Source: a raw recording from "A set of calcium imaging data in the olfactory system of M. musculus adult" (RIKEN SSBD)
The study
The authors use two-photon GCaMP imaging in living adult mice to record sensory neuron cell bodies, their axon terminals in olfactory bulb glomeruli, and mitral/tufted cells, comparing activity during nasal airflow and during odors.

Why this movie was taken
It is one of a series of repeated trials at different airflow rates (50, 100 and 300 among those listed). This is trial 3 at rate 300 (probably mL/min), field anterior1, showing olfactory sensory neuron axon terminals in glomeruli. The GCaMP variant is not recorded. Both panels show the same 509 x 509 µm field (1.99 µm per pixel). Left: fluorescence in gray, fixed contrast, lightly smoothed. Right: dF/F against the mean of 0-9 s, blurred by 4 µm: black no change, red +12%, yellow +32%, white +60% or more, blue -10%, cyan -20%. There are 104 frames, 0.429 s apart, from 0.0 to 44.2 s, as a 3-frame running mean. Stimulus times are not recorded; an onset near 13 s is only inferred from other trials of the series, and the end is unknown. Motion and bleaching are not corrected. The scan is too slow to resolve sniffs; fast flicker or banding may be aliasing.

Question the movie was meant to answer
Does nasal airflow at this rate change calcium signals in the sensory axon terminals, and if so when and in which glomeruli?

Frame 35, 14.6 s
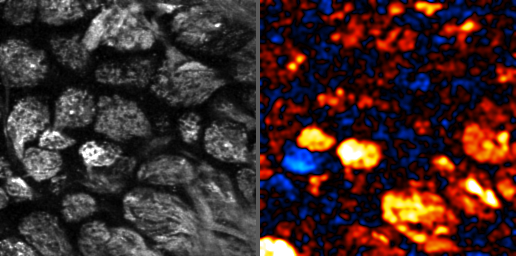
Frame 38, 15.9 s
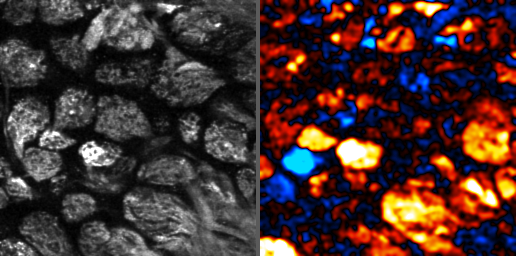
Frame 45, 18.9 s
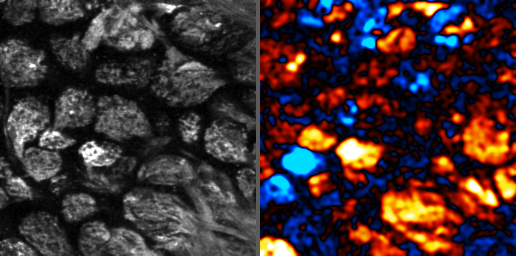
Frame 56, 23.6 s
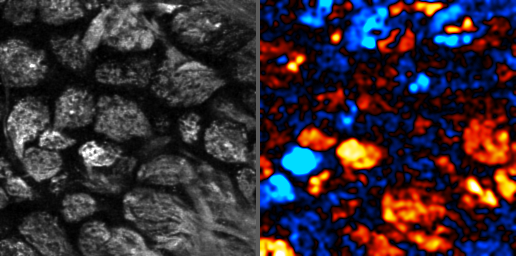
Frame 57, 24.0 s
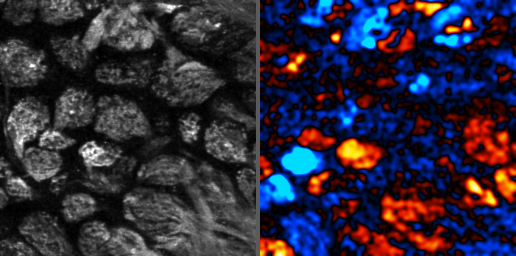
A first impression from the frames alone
A late-recruited glomerulus leaves a ring-like residue that outlasts all other excitation and fluctuates. Seen: this glomerulus starts to rise at about 14.6 s, peaks near 17.6 s after the others, and keeps 10-15% when they reach baseline at 25.3 s. Its rim then holds about 20-30%, dips near 33 s and strengthens at about 36 s (bright in the 36.5 s close-up), fading by 44.2 s. In late close-ups (33.9-41.6 s) the raised part forms a C shape around a flat core. Inference: one axon group may show after-discharge, or a second receptor population may share the territory, while the core terminals empty. A shell of terminals moving into focus, or a clipped glomerulus at the field edge, could also do this; re-strengthening favours activity but does not prove it.

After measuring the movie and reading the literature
A smell-nerve cluster stays bright after strong airflow
In three of three trials with the strongest airflow, one small cluster of smell-nerve endings stayed bright for 15-20 seconds after its neighbours had gone dark, but a slow shift of the tissue may explain it as well as lasting nerve activity.

The untestable point comes first: without a red structural channel or a z-stack, this movie cannot say whether the lasting brightness is calcium or tissue shift, and my closest substitute test was unfavourable.

What is seen is solid. In 3 of 3 trials at rate 300, one small unit at the right edge stays bright after the other glomeruli have returned to rest: late dF/F 0.35, 0.35 and 0.28, above every one of more than 1,400 overlapping matched sites per trial, and above 3 SD until the recordings end. The three late maps predict one another well (cross-validated R2 0.82-0.88). In 0 of 3 lower-rate movies is it clear, but there the unit was barely driven.

Parts of the first reading fall away. The rebound at 36 s is a field-wide rise. The core was never strongly active, so it does not empty, and the C shape is the upper unit's ordinary response map. The ring is not exclusive: in trial 1 the lower lobe persists too. Late recruitment depends on field correction: corrected, at most 2 of 184 sites are as late; uncorrected, 80 of 415 in trial 1 and 17 of 321 in trial 2.

Processing is an unlikely cause. A 3-frame mean smears about a second, not fifteen; blur cannot create a residue absent from neighbours; the gray and color panels agree; there is no gray saturation; bleaching would dim. Unknown detector offset and gray black level make the percentages approximate. Lateral motion is below 0.1 px.

Focus is different. Two tissue-like spots at the top of the field darken during airflow and recover slowly, and the rim mirrors them in all three trials (weights 0.73-0.85, R2 0.88-0.92). A slow integral of the fast neural response, 16-20 s, fits equally well (0.92-0.93). For calcium are the better cross-validated fit of the stimulus map, the recovery of the adjacent glomerulus, and a 50-rate movie in which the spots reverse without the rim following. I put calcium at about 50% and tissue shift at about 40%.

If it is calcium, firing, slow clearance and lingering odour remain untested. Airflow responses that differ among mouse glomeruli are known, and receptor-specific slow termination is known in Drosophila; only the persistence in this unit would be new. The likely source paper was not readable. A z-stack movie with a red marker decides the first question; filtered against scented air at equal flow addresses the second.

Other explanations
1. Slow focus, tissue or vascular shift with strong airflow (about 40%). For: the mirror-image fit above in 3 of 3 trials; spots half-drop at 15.9 s, as the rim is rising; raw late correlation of spots and rim -0.79, -0.36, -0.78; focus templates explain 37-59% in cross-validation. Against: spot weights do not carry over to the other rates (0.11, -0.13, 0.13); no other site among 1,113-1,223 has such a weight (maxima 0.55, 0.37, 0.27); quadratic-detrended late correlations are inconsistent (-0.61, 0.28, -0.24). That the spots are tissue is itself inferred from their bipolar look.
2. Both: a fast calcium response with a focus residue on top. Not separable; shared between the two figures.
3. Lateral motion (about 3%): local shifts at most 0.08 px; simulated 0.25-0.5 px shifts change the rim by at most 0.07; motion-only regressors explain 13-19%.
4. Averaging, display, saturation, clipping, bleaching, other (about 7%): see full report.
5. If calcium: two neighbouring glomeruli explain the upper/lower difference more simply than one mixed glomerulus; it holds in 2 of 3 trials (trials 2 and 3).
6. If calcium: mechanosensory after-discharge against odour carry-over or slow calcium removal: undecided, with no flow trace or filtered-air control in the record.

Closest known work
Nearest opened: PMC13116878 (in part) states, citing Iwata 2017 and Carey 2009, that airflow drives OSN axon responses in about 50% of glomeruli, with amplitudes differing between glomeruli. Same stimulus and compartment; no outlasting glomerulus in the passages read. Left as new, only if calcium: one unit whose signal outlasts the flow.
PMC6768483 (in part): OSN glomeruli in lateral bulb respond to odour removal and pressure change. Same: input after odour delivery. Differs: driven by vacuum onset, wide-field.
PMC4735300 (in part): in Drosophila, certain ligand-receptor pairs give tonic firing for minutes after a brief pulse. Same: channel-specific slow termination. Differs: insect, known ligand, spikes.
PMC6265328 (in part): functionally mixed glomeruli, 4.8% in OMP+/- and 24.7% in OMP-/- mice; odour tuning, not decay.
PMC8270923 (in part): typically two presynaptic activity patterns per Xenopus glomerulus; sensitivity, not persistence.
PMC12506969 (in part): mice discriminate airflow rates.
PMC6597857 (in part): OSN latency and duration per inhalation.
PMC4585128 and PMC9352350 (opened): no matches for persistence terms.

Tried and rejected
Rebound at 36 s as activity: gone after field correction. Emptying core and exclusive ring: not supported. Lateral motion: too small. My own earlier reading that the rim is later than nearly all others in 3 of 3 trials: without field correction it holds only in trial 3. My earlier 72% for calcium: lowered after a check. In-sample focus templates (41-62%): replaced by cross-validation (37-59%). Free exponential fits after 26 s vary (rim 17, 34, 16 s) and are not claimed as a property. A flow threshold: not claimed, because only three weakly driven lower-rate movies were opened. Small persistent blobs at top and upper left: not pursued; near tissue-like spots.

